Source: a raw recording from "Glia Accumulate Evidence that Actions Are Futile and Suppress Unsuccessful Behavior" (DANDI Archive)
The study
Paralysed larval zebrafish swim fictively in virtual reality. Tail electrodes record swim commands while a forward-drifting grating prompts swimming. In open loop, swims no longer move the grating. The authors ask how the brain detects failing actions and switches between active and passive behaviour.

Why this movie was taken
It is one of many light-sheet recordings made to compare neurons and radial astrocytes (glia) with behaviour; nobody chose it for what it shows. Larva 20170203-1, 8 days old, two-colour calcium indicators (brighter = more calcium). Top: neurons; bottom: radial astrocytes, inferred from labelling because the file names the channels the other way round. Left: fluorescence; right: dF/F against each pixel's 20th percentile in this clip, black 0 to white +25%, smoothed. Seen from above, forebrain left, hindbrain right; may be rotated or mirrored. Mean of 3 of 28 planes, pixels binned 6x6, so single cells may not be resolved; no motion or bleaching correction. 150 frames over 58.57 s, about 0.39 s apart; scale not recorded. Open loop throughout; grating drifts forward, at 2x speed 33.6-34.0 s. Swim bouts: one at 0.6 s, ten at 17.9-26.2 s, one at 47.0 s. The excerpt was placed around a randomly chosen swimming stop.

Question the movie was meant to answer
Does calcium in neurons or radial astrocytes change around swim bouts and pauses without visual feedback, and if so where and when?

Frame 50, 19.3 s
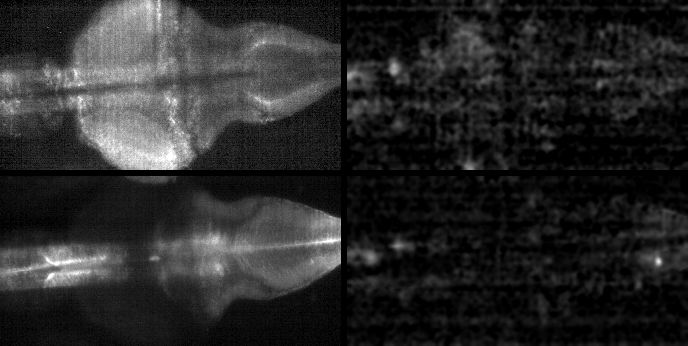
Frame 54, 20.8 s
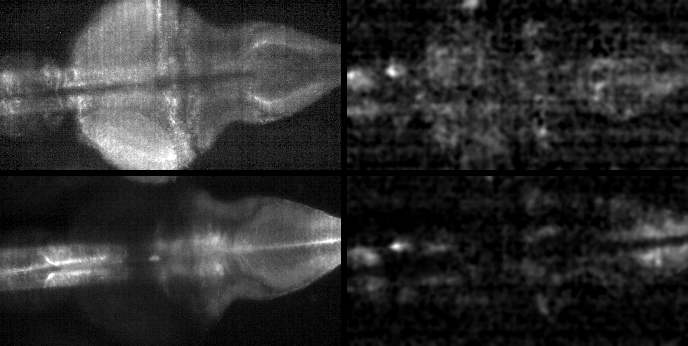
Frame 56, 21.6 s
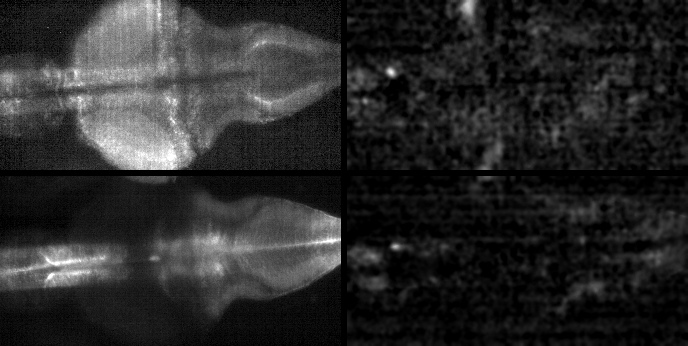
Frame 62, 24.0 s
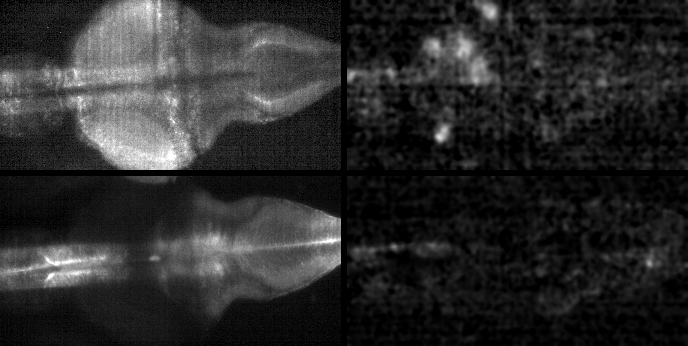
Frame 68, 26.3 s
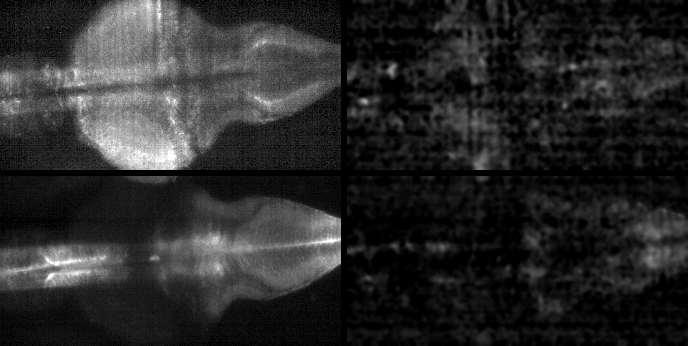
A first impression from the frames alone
Astrocyte calcium rises with the ten-bout episode, outlasts the neuronal rise, and spares the midline. Seen: within about 0.6 s of the first bout, both rear flanks brighten in the glial channel. At 20.8 s they form two bright flanks around a dark midline wedge, although the midline holds the strongest label. The signal fluctuates until 26.3 s, and a weak haze remains after hindbrain neurons are quiet (about 28-32 s). The lone bouts at 0.6 and 47.0 s show no such rise. Known: open-loop swimming raises hindbrain astroglial calcium in other larvae. Inference: the signal sits mainly in processes and may need repeated swims. Failure and effort are not separated, and movement in depth could add to both channels.

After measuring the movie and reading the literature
Hindbrain glial signal flickers with swimming, then lingers
When this paralysed fish larva made a run of futile swim attempts, the glial channel at the back of its brain brightened together with nearby neurons and then kept a faint glow for a few seconds, but whether the quick part comes from glia at all is untested.

Three tests the wider claim needs could not be run: depth registration, a check for neuronal expression of the glial indicator, and closed-loop glia. Cause is therefore untested.

What is seen is solid for one episode in one larva. Both flanks of the caudal hindbrain brighten in the glial channel, averaging 6.3% early and peaking near 10.5%, far outside quiet noise and shifted-window controls. The bright midline changes by 1-2%. After swimming, flank neurons are back at baseline while flank glia remain 1.25 +/- 0.15% up at 28-32 s.

The rise is mainly fast. It tracks flank neurons at zero lag (r about 0.9) and does not build up. In single-colour other6 there are 1, 8 and 5 glial peaks for 1, 8 and 5 bouts and none outside. Elsewhere the count is less kind: 36 of 39 in other2, where bouts come almost as fast as frames, 5 of 12 here, 10 of 23 in other5 and 0 of 11 in other3. So one transient per bout is shown only in other6. The idea that repeated swims are needed is contradicted by one lone bout there and fits the two here.

The slow tail repeats partly. Flank glia outlast flank neurons in other3's later runs and in other5, not in other2. It agrees with delayed astroglial calcium after futile swims described in PMC12265949, but nothing here tests noradrenaline or failure.

Bleed-through is a poor explanation in this movie: tectal events pass into the glial channel about forty times too weakly, and two glial spots leave almost no neuronal trace. In-plane motion predicts less than a tenth of the peak change, but depth movement stays open. A map match between channels that I first counted as support vanishes in this movie when held out (r=0.02) and is moderate in other2 and other5 (0.50, 0.51). Averaging three planes with 6x6 binning also mixes glia with neuropil, so glial processes and neurons carrying the glial indicator cannot be told apart.

The nearest paper opened, PMC13104814, already describes fast swim-synchronised and slow astroglial signals in gfap:GCaMP6f larvae under hypoxia. What is left is a narrow point: in open loop, the flank glial signal is mostly neuron-locked, with a small slow remainder. The Cell paper could not be opened. It is worth a caution when hindbrain glial dF/F is read as accumulated failure.

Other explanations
Depth movement (not testable, no neighbouring planes): 15%. For: paired lateral dimming at the same sites in both channels. Against: the bright midline barely changes; in-plane shift is at most 0.04 binned pixel; shift plus a defocus proxy explain 5% of the peak-frame change, predicting 0.09 of 1.38 raw units. The proxy is not a depth measurement. Against my reading: a uniform gain term raises the fit to 55%, and in other6 in-plane shift correlates with the fast part at 0.65 (ROI mis-fitted).

Neuronal light in the glial channel: about 5% as main cause here. Tectal events give dA/dN 0.08-0.09, flanks 3.6-3.9, and other6 is single-colour. It may explain other5's small fast part (0.16).

Glial light in the neuronal channel: cannot explain the match in full. Two glial spots (dA 1.5, 2.5) leave dN 0.03 +/- 0.02 and 0.01 +/- 0.03 against flank dN/dA 0.16-0.19. A third spot, inside the flank, gives dN 0.17 for dA 1.5, but it lies in the responding flank region.

Neuronal expression of the glial indicator: not tested. For: zero lag; held-out map match 0.50 in other2. Against: bright midline and radial pattern; 0.02 in main. Which dye each larva carries is inferred.

Accumulation of failed attempts: the fast part does not accumulate here; futility, effort and swimming are not separable in open loop only.

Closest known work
Nearest: PMC13104814 (opened; passages and captions). In gfap:GCaMP6f larvae it separates slow and fast astroglial calcium, reports fast astroglial dynamics synchronised with swims during hypoxia, and compares somata with processes. Same: fast swim-linked plus slow glial signals, strong in dorsal hindbrain. Differs: hypoxia rather than open loop; no frame-by-frame two-colour comparison of hindbrain flanks with neurons seen in what I read.
PMC12265949 (opened): same futility task; delayed noradrenaline-driven astroglial calcium before passivity. Covers the slow part.
PMC12889612 (opened): astrocyte calcium rises with futile swims and stays up until the next evoked swims. Covers the slow part.
PMC10783638: not in the open collection. PMC8215280: abstract only, global against local astroglial signals.
Left as new: only the zero-lag, near-equal flank signal beside a quiet midline in open loop, cause untested.

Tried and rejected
Set aside as main cause: in-plane motion, bleed-through either way, chance timing. Rejected: accumulation within this episode.
Withdrawn from my first report: that the N-A map match supports the reading in main. The values 0.58 and 0.80 shared a reference with the glial channel; held out, they are 0.02 in main, 0.50 in other2, 0.51 in other5, 0.24 in other3. Also withdrawn: slow outlasting in 4 of 4 movies, since other2's flank does not show it relative to neurons.
Automatic midline fits failed on other5 and other6; lines set by hand were used in checks. Lateral dim patches in other3 and other5 glia may reflect delayed rise and are not used.
Projection, averaging, excerpt: the mean of 3 planes and 6x6 binning mixes somata, processes and neuropil, so it could create the appearance of one flank signal in both channels; the 20th-percentile baseline is set within this clip but raw change shows the same contrast. The excerpt was placed around a swimming stop and holds one long episode, so a rise with swimming is partly selected. Smoothing does not explain it: traces come from unsmoothed left panels.

